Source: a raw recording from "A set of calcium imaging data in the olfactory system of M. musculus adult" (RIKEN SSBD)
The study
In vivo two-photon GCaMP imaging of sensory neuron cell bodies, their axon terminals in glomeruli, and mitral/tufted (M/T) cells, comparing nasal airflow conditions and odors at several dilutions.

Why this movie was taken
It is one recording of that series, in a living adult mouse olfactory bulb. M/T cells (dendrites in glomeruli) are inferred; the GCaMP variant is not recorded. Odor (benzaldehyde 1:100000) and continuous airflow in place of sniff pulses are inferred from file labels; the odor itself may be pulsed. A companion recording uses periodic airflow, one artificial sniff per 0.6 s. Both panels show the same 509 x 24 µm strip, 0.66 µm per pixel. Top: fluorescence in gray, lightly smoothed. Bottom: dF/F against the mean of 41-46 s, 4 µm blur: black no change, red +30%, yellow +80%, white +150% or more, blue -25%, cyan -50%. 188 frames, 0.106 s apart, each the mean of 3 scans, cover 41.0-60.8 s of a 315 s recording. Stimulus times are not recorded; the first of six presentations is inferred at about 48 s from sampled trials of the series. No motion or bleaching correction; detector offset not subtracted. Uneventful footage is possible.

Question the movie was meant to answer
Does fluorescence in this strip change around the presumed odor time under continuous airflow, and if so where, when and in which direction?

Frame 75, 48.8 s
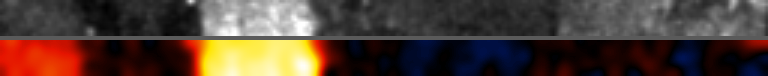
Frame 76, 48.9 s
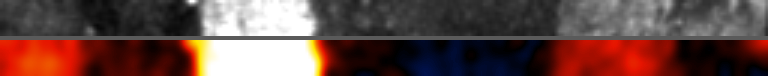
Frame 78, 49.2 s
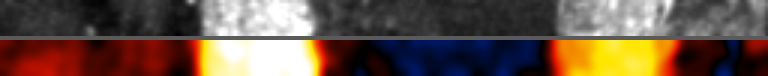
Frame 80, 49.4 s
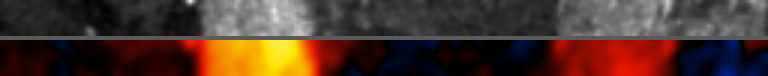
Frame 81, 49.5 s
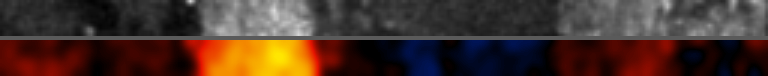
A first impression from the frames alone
Two volleys 0.74 s apart under continuous airflow, with no third. Frames show three glomeruli exciting at 48.8-48.9 s and again at 49.5-49.7 s, clearing by about 50.2 s, with no further volley to 60.8 s. Established knowledge: inhalation normally paces M/T bursts, and external tufted cells can burst rhythmically. Inference: the sniff rhythm has been removed, yet the response is still divided into bursts and stops after two. A pulsed or brief odor supply, residual breathing, or network bursting that needs odor could produce this. The notes report two volleys about 0.6 s apart in the periodic-airflow companion, so the two-burst shape may come from the odor supply or circuit rather than from sniffing. Two events cannot establish a rhythm.

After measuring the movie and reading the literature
Two odor bursts without sniffing, cause untested
With air said to flow steadily through one mouse's nose, three odor-processing spots in the brain lit up twice about 0.7 seconds apart during one odor presentation; the odor may simply have come in two puffs, but this could not be tested.

What could not be tested comes first. There is no odor, nasal pressure or breathing trace, and this movie holds one of six presentations. The cause of the double response is therefore inferred.

What is seen is firm but narrow: in one presentation under nominally continuous airflow, 3 of 3 responding glomeruli and a weaker zone brighten twice. The dim-end glomerulus reaches 1.30 and 1.13 dF/F and almost returns to baseline between; the strongest exceeds 3.1 and 2.8; the third reaches 1.33 and 0.66, against baseline scatter of 0.05-0.09. A non-responding strip does not brighten and shifts are sub-pixel. Averaging three scans blurs over 0.1 s and cannot make troughs several frames long. Excerpting matters more: we see one presentation, so neither repetition nor rhythm can be judged. Display clipping lowers only the strongest peaks.

No third burst follows in 2 of 3 glomeruli, which undershoot instead. The third has a bump at 50.5 s that odor-free fluctuations match.

The interval is about 0.65-0.72 s and not one exact 0.74 s. Half-rise gives 0.72 and 0.735 s in two glomeruli but 0.61-0.64 s elsewhere; a two-pulse model gives 0.71, 0.72-0.75 and 0.66 s. I first thought this indistinguishable from the companion's 0.6 s sniff clock, because burst centroids agreed. The model went against that: a 0.60 s gap fits worse in 2 of 3 glomeruli, while the companion's strongest glomerulus fits 0.60 s. The model is approximate, so a difference between movies is suggested, not shown.

Two odor puffs on steady air remain the simplest account, at about 60%. Distant glomeruli share the trough and the end, the companion shows exactly two volleys in the same 3 of 3 glomeruli, and the record warns that odor may be pulsed. M/T activity following odor pulses is known (nearest paper opened: PMC9145232).

Residual breathing is not excluded. After the response weak 1.3-1.4 Hz peaks, close to the burst interval, appear in 5 of 6 regions; none exceeds correlated noise, whereas the companion's sniff rhythm is detected in every test. Circuit bursting is not excluded either: intervals differ among glomeruli, and multiphasic responses to one inhalation are reported (PMC6597857). The companion includes sniffs and cannot separate these accounts.

The probable source paper, Iwata and colleagues 2017 (my inference), was not found in the open collection. Its Methods would probably settle whether odor was pulsed.

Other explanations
(a) Circuit or network bursting during one odor step: about 18%. For: half-rise intervals differ between glomeruli (0.61-0.735 s), the interval is not pinned to 0.6 s, an undershoot follows, and multiphasic M/T responses to one inhalation are reported (PMC6597857). Against: shared trough and offset in 3 of 3 glomeruli. 
(b) Residual breathing or unsteady flow modulating one odor step: about 14%. For: weak 1.32-1.41 Hz peaks (0.71-0.76 s) occur after the response in 5 of 6 regions, near the interval, and all six had post-response 1.35 Hz power 4.1-9.4 times the median. Against: none exceeds AR(1) noise (common signal p = 0.25). A rhythm acting only on odor access is not excluded. An unexplained 2.5 Hz peak in the shift estimate does not match the interval. 
(c) ON and OFF responses to one odor step: about 6%. For: two events only. Against: near-equal amplitudes in G1 and G2. No direct test. 
(d) Motion, focus, averaging or display artefact: under 2%. Three-scan averaging blurs over 0.106 s and cannot create troughs several frames long; responses are glomerulus-bounded, with no matching rise in the control strip and sub-pixel shifts.

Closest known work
Nearest: PMC9145232 (passages opened): mouse M/T cells couple to 2 Hz and 20 Hz odor pulses more than to constant odor. Same: M/T output follows odor pulses. Differs: electrophysiology, natural breathing, odor mixtures. 
PMC8127944 (passages opened): glomerular M/T GCaMP6f follows plume fluctuations, best in the strongest glomeruli. Differs: awake, sniffing, widefield. 
PMC3027679 (passages opened): continuous nasal airflow gave no slow LFP rhythm in rats. Differs: no odor in that test, LFP. 
PMC6597857 (passages opened): M/T responses to a single artificial inhalation can be multiphasic. Differs: 150 ms inhalations. 
PMC7378796 (passages opened): sniff-locking in GCaMP6f. Differs: not continuous flow. PMC12506969, PMC3432043, PMC6325545 and PMC12236928 were opened for keywords only, nothing used. 
Left as new, if anything: two M/T volleys in one presentation under nominally steady nasal flow; not new if odor was pulsed.

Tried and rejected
Rejected: motion (sub-pixel) and display artefact. Third volley: none in G1 or G2, undecided in G3. Rejected: one exact 0.74 s interval common to all glomeruli. Withdrawn: my earlier claim that the interval is indistinguishable from 0.6 s; the centroid test supported it, the two-pulse model went against it in 2 of 3 glomeruli. The model is simplified (assumed rise 50 ms, free decay), misfits unclipped G2 (rms 0.145 against SD 0.056) and gives an implausibly short companion G3 (0.474 s). Companion weak zone by centroid (0.74-0.90 s) was unreliable. Hidden rhythm: not above noise, but weak 1.3-1.4 Hz peaks noted. First calibration script had a syntax error, rerun as a check. Ten searches found neither the source paper nor a report of two-burst responses to steady odor in steady nasal flow.

